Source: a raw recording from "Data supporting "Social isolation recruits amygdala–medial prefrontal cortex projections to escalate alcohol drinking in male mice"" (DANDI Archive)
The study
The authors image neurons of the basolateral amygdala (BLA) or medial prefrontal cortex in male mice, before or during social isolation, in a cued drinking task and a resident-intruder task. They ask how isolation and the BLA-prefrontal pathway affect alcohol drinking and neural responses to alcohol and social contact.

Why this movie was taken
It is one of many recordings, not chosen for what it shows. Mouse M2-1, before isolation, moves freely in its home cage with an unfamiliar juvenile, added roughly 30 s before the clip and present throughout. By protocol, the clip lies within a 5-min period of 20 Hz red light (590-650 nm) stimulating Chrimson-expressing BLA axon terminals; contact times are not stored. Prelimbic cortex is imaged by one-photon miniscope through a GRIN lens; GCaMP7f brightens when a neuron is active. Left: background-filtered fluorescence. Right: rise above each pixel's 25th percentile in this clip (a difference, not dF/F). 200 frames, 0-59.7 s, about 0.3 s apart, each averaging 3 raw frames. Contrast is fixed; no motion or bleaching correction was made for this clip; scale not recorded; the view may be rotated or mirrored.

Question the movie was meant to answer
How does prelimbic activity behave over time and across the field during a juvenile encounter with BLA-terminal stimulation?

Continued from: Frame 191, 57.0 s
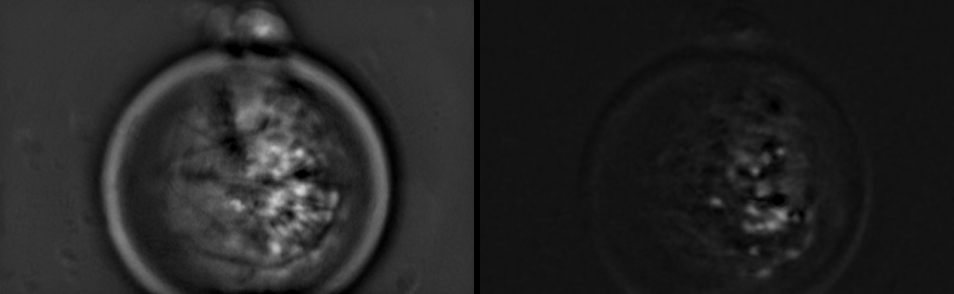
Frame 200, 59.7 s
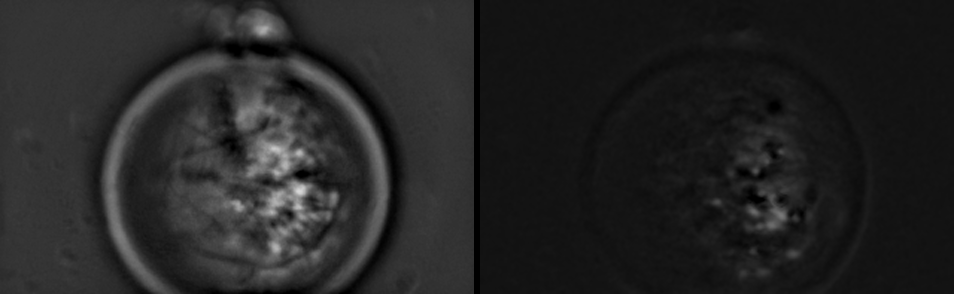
Prelimbic activity stays low as the clip ends, with the lower row the main active group. The upper neuron toward the lens edge fades gradually, and the vessel-rich-side soma loses some of its signal by about 58.5 s. The lower row softens only slightly, with its lens-edge end lasting longest. A cell near the lower lens edge, just appearing at 57.0 s, strengthens by 57.3 s and stays on, so recruitment has not stopped. These small, unequal losses fit separate cells winding down with few new bursts to replace them.

The round dark spot just above the lower row holds until about 58.8 s, then is narrowed and crossed by a thin oblique strand joined to the row by 59.4 s. The tissue does not move enough to produce it, so this is probably fresh calcium signal, in a process or in the quiet neuron beginning to fire again; the clip ends too soon to tell which.

Across the clip, then, activity stays confined to one side and passes among neurons under a nominally steady train. With no stimulation-off period within it and no contact times, the clip cannot assign these changes to BLA or social input.

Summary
Prelimbic neurons combine BLA excitation with recurrent and inhibitory local input; GCaMP7f reports each cell's recent spiking. From 0.0 s, a subset on one side of the lens is active, and activity then passes among its members. A middle group bursts around 8-10 s and tapers as a compact cell beside it takes over by 12.6 s. Neighbours join that cell by about 20 s, so activity accumulates to a peak near 23-24 s before outer members fade. The cell that opened the clip probably dominates again at about 36-39 s, its neighbour from 41.4 s into the mid-40s, and an upper cell at 51 s. From about 52 s activity falls and then stays low, with a faint lower row left at 59.7 s. Most sites rise over a second or more and lose half their signal in about 3-6 s, slower than GCaMP7f should decay. Firing may build up and taper, but such a common pace could also reflect slow calcium clearance. The elongated signals at 28-33 s and 41-45 s are probably calcium in processes or adjoining cells: the vessels move by less than a twentieth of a cell width, far too little to create them.

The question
The movie answers partly. It describes the activity: a sparse, changing set of prelimbic neurons fires in turn on one side, while the vessel-rich side stays mostly quiet. The frames at 0.0, 20.1, 30.9 and 44.4 s show different cells dominating, and 59.7 s shows the late low. Thus a nominally steady BLA train did not hold these neurons at one common level. A clip from the same mouse with a juvenile but no stimulation looks much alike: the same side is active, about as many bursts occur, cells fade over seconds, some signals are elongated, and total activity falls by more than half over 30 s before recovering. None of these features therefore requires BLA stimulation. The two clips are not matched in day or contact, and this one has no light-off period, pre-juvenile baseline or contact times, so the contributions of stimulation and the juvenile remain unknown. Quiet on the vessel-rich side may reflect sensor expression or focus.

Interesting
1. Neighbouring neurons often trade dominance over seconds, as at 39.6-41.7 s. This need not mean local inhibition. Cells one to three widths from a new burst do dip more often than in time-shifted data (38% against 27%), but the average dip is about the size of the dim halo that background filtering leaves around isolated bright cells. I am fairly confident that the exchanges alone do not show competition. Demixed traces from unfiltered recordings, then interneuron silencing, would test it.

2. Dark spots late in the clip probably mark quiet neurons rather than suppressed ones. The round spot at 51-58 s lies where the compact cell's partner fired earlier, and an upper site dark at 59.7 s had been nearly as low at 9-14 s. My confidence is moderate. A longer baseline with light-on and light-off periods would show whether either cell drops below rest.

3. A soma toward the vessel-rich side and a thin curved line brighten near 45 s and fade together; their signals track each other closely from 40 to 60 s. The line is probably a calcium-filled neurite; confidence is moderate. Two-photon imaging of sparsely labelled cells would show whether they connect.

